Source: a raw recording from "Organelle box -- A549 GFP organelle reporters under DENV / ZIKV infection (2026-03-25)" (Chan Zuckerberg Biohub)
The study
Live A549 human lung adenocarcinoma cells, each well carrying one GFP-tagged organelle marker, were imaged in 3D every 6 h on a spinning-disk confocal in Dengue-infected, Zika-infected and two uninfected replicate wells.

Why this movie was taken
It is one of many fields collected to follow organelles with and without infection, not chosen for what it shows. This is an uninfected control, well B1; with this marker there are 18 uninfected, 9 Dengue and 9 Zika fields. Left panel: GFP-tagged NPM1, a nucleolus marker, in grey. Right panel: label-free phase of the same field, one plane, reconstructed from brightfield. Scale 0.353 µm per pixel. Only 4 frames, at 0, 6, 12 and 18 h after the first, so cells can move, divide or detach unseen between frames. GFP is a maximum projection that may not span the cells' whole depth, shown at gamma 0.7 with fixed contrast; the brightest parts can saturate. No correction for bleaching, drift or focus was added. No virus was added to this well, and no channel reports infection. Fields of one well may overlap and are not independent replicates.

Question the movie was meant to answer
In uninfected cells, what do the NPM1 signal, cell shape and cell number do over 18 h, as a baseline for the infected wells?

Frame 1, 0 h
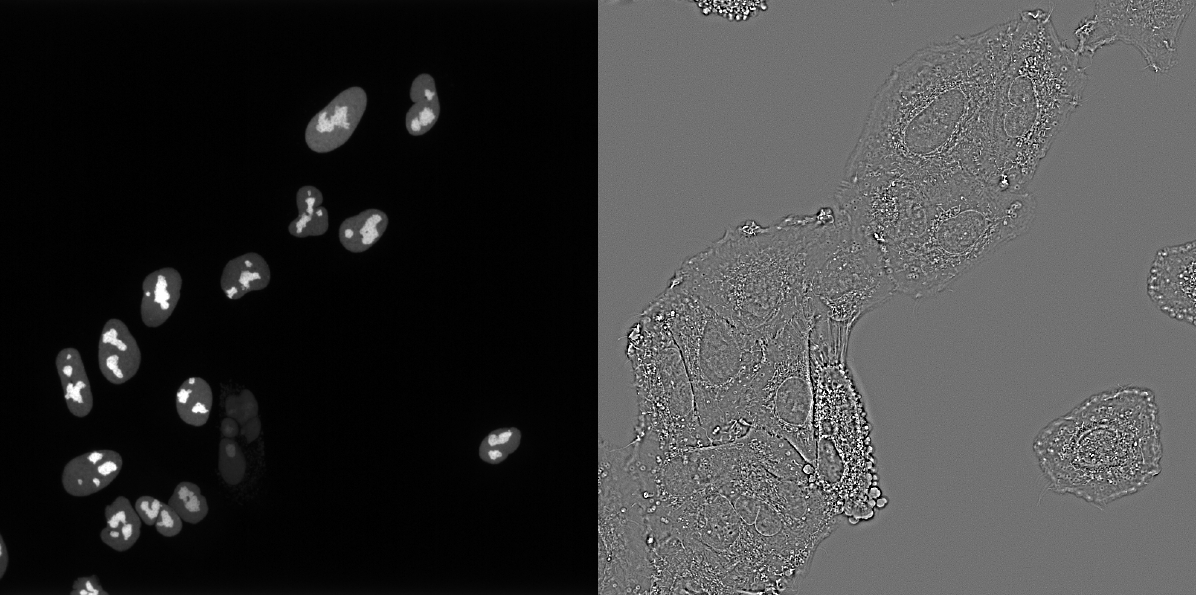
These A549 lung carcinoma cells are making ribosomes, and NPM1-GFP marks where. NPM1 is a multivalent, RNA-binding protein that concentrates in the granular component, the outer nucleolar layer where pre-ribosomal subunits mature; it also exchanges with a dilute nucleoplasmic pool. Nucleoli form around active ribosomal DNA and, in other work, disassemble at mitosis and round up or release NPM1 when rRNA synthesis is blocked. This uninfected well asks how much nucleoli, cell shape and cell number vary over 18 h without virus.

Most of the roughly 16 nuclei look like active interphase: each holds one to several irregular, lobed nucleoli above a weaker nucleoplasmic signal, a shape that fits ongoing rRNA transcription but does not measure it. No cell shows the dispersed NPM1 of mitosis. Several nuclei are indented or lobed, not unusual in this aneuploid line. Most cells lie flat in a cohesive island with open substrate around it, so they have room to spread, and one cell sits alone.

One cell at the island's edge differs: it is narrow, densely granular and blebbed at one end, with several faint nuclear bodies and only weak, rounded NPM1 foci. It is probably a stressed or dying multinucleated cell, though low reporter expression could explain the dimness.

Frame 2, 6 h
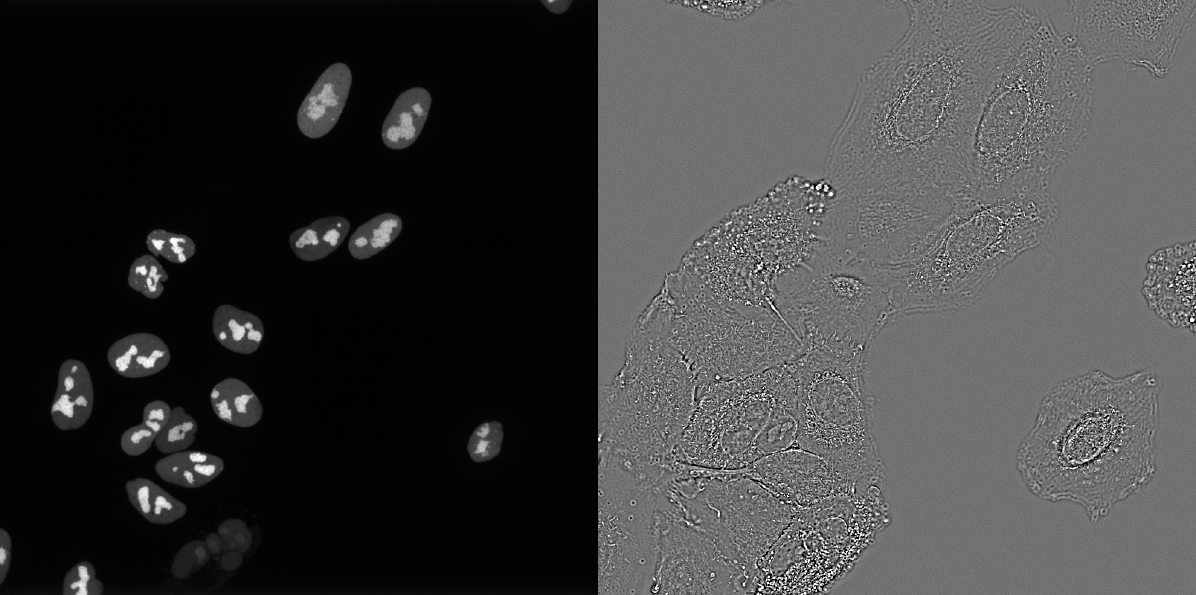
One cell in the island has probably divided. Where there was one nucleus with a large compact nucleolus, two small adjacent nuclei now sit near the outer edge, with angular nucleoli and scattered NPM1 specks in the nucleoplasm. The specks fit early G1: in other work, nucleolar proteins gather in prenucleolar bodies after mitosis and then join the reforming nucleoli (PMC5023730). Mitosis itself fell between frames. Adjacency alone would not show division: deeper in the island a two-lobed nucleus and a ring-nucleolus neighbour, already side by side at 0 h, lie within one cell outline, so that cell is probably binucleate. Another nucleus at the field edge probably migrated in.

Elsewhere, interphase nucleoli persist. Several nuclei keep recognisable nucleolar patterns, including one with four nucleoli that travelled roughly 35 µm, so the island's cells rearrange without dismantling their nucleoli. Cells at the island's far end spread into thin lamellae, and two once-indented nuclei become smoother ovals, perhaps flattened by that spreading.

The faint, multinucleated cell has moved about 40 µm along the island's edge to the field border and broadened, remaining attached. That weakens my earlier suggestion that it was dying; its low NPM1 signal persists, cause unresolved.

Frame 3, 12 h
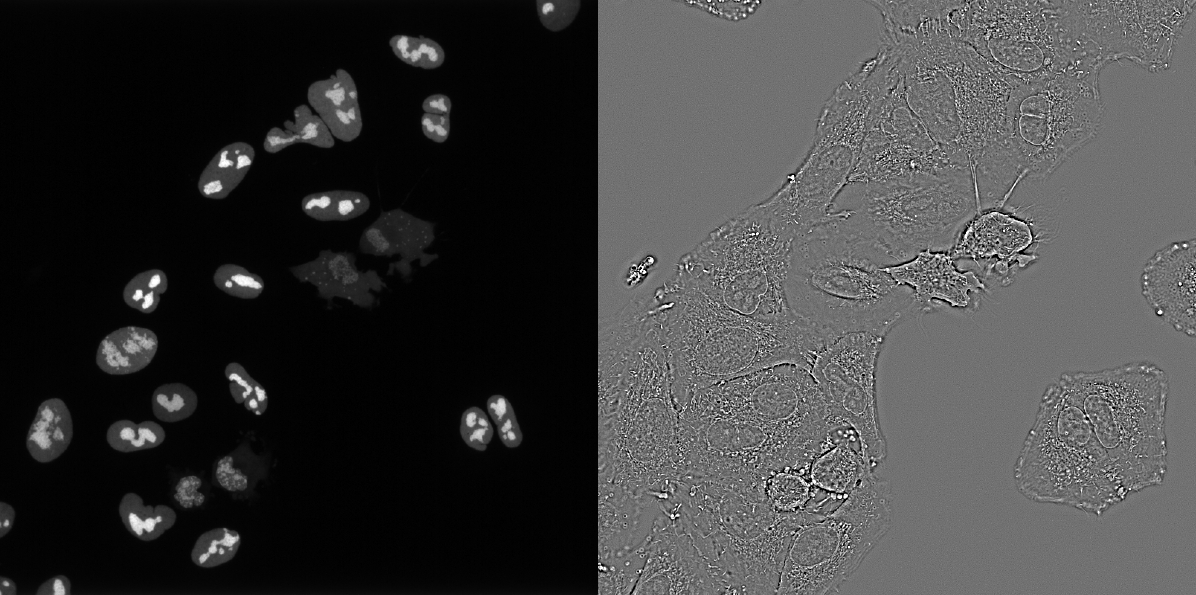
The island has entered a burst of division, and its cells show NPM1 at several stages of leaving and rejoining nucleoli. At the open edge, a probable daughter pair holds roughly two thirds of its NPM1 signal in the cytoplasm, with small foci and a faint mesh over the chromosome region. One cell is still rounded on retraction fibres while the other spreads, which fits telophase. A second rounded pair looks slightly later: about a fifth of its NPM1 remains cytoplasmic and the rest gathers as grains in small nuclei. In other work, mitotic kinases switch off and nucleolar proteins reassemble as rDNA transcription resumes (PMC5023730).

Two large nuclei carry frayed, dimmer nucleoli, probably in late G2 or prophase, although stress could also loosen them. The isolated cell now holds two nuclei with formed nucleoli inside one continuous outline; it probably divided mitotically earlier in this interval, but I cannot tell two sister cells from one binucleate cell. A notched nucleus, likely one of the 6 h daughters, has lost its specks, supporting early G1.

Visible nuclei rise to about 25. The three pairs explain only part of this; one cell probably entered from beyond the island's far end, and other new nuclei there, including a deeply folded one, have no clear parent. The faint multinucleated cell is no longer recognisable; it was at the field border at 6 h, so it may have left, though death is not excluded.

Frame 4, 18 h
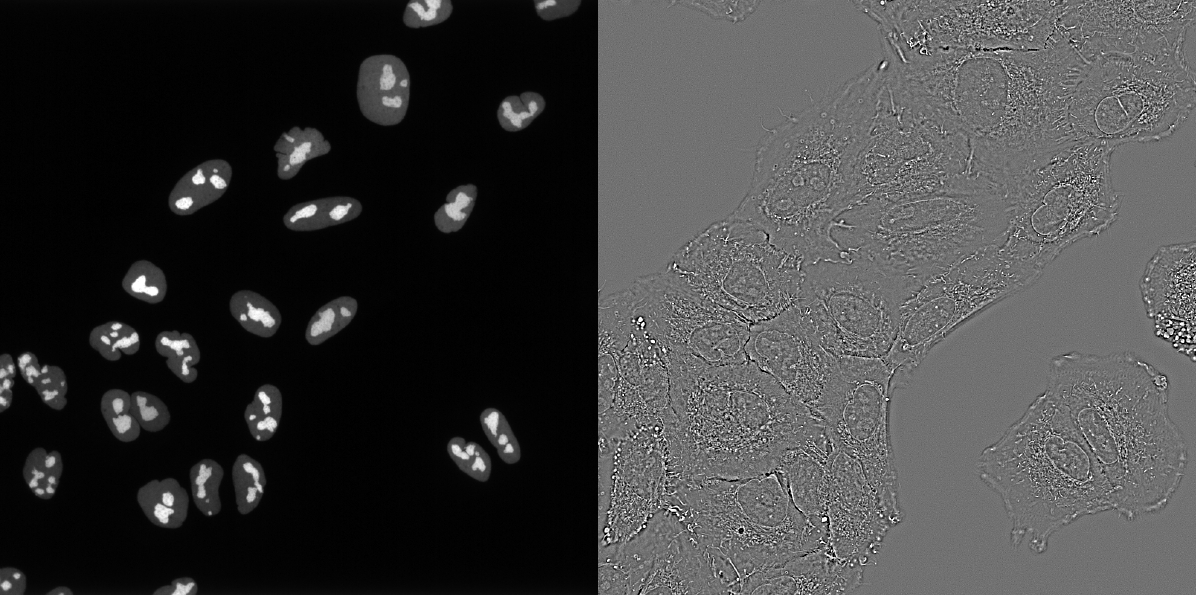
The cells that were dividing at 12 h have returned to interphase, and none now shows dispersed NPM1. At the open edge, where the telophase pair sat, a spread, elongated cell holds a nucleus with a large lobed nucleolus; the nucleus farther along that edge is probably its sister. Both nucleoli are about as bright as those of the probable mother at 0 and 6 h. The second pair has also flattened, into two neighbouring cells with formed nucleoli. NPM1 has therefore left the cytoplasm and reassembled around nucleoli within 6 h, though these frames cannot time it more closely.

Both frayed nuclei are gone, and small nuclei with several separate nucleoli lie in their regions. That favours my G2/prophase reading over stress, although the divisions went unseen. Non-dividing neighbours keep their nucleolar patterns. Several nuclei notched or folded at 12 h have smoother outlines, and a cleft that crossed one nucleus almost completely now reaches only partway, so these folds can relax within hours, perhaps as the cells spread.

The baseline is growth: visible nuclei rise from roughly 16 to 27 over 18 h through division plus some migration, and cells cover about 67% of the field instead of 45%. The isolated nuclei stay together; a thin line between them and a waisted outline now favour two sister cells. The probable binucleate cell still has both nuclei.

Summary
These A549 cells build ribosomes in nucleoli, where NPM1 concentrates by binding RNA and other nucleolar proteins, exchanging with a weaker nucleoplasmic pool. At 0 h, about 16 nuclei, mostly in a cohesive island, hold bright, lobed nucleoli, as expected for active interphase. By 6 h, one pair of small nuclei with NPM1 specks is probably newly divided, while neighbours migrate and spread with their nucleoli intact. At 12 h, one probable telophase pair has about two thirds of its NPM1 in the cytoplasm, a second rounded pair has grains gathering in small nuclei, and two large nuclei carry frayed nucleoli, probably approaching mitosis. By 18 h, both pairs' regions hold spread cells with formed nucleoli, and the frayed nuclei have apparently been replaced by smaller ones. Mitosis therefore releases NPM1 only temporarily; in other work, mitotic kinase inactivation and resumed rDNA transcription rebuild the nucleolus (PMC5023730). A dim multinucleated cell, present at 0 h and at the field border at 6 h, is not recognisable later.

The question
Partly answered. In interphase, NPM1 stays nucleolar with a weaker nucleoplasmic pool in all four frames, although nucleolar number, shape and brightness differ among cells. Dispersed or granular NPM1 accompanies division, most clearly at 12 h, and is resolved by 18 h. Cells remain mostly flat and attached, spread and rearrange, and round up around division; their cover rises from about 45% to 67% of the field. Visible nuclei rise from roughly 16 to 18, 25 and 27, through division plus some migration. Whole nuclei clear of the field border number about 14, 15, 21 and 21, so the last rise is mostly at the edges. One field, 6 h gaps, unresolved parentage and some saturated nucleoli prevent a growth rate, death rate or quantitative NPM1 baseline. Infected wells should be compared with dividing cells accounted for.

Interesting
1. At 18 h, the probable telophase daughters have dimmer nucleoli than many neighbours, but their probable mother was equally dim at 0 and 6 h. This fits a low-reporter lineage better than slow NPM1 recovery after mitosis. Moderate confidence, because the lineage is inferred across 6 h gaps; unsaturated imaging every 10 min with endogenous NPM1 staining would test it.

2. Some nuclei are deeply cleft or fan-folded at 12 h yet retain bright nucleoli, and several look smoother at 18 h. Cytoskeletal forces, weak lamina or abnormal division could fold them. The folding is clear, its cause unknown; lamin and actin labelling plus brief myosin inhibition would test tension. A membrane label would also test whether the close nuclear pair in the island belongs to one binucleate cell, as its outline suggests, and whether the isolated pair is two cells, as seems likelier by 18 h.

3. The dim multinucleated cell kept weak NPM1 while moving along the island by 6 h. It might be a polyploid cell with reduced nucleolar activity or simply poor reporter expression. Multinucleation is fairly secure, low activity is not; endogenous NPM1 staining, rRNA labelling and longer tracking would decide and show its fate.

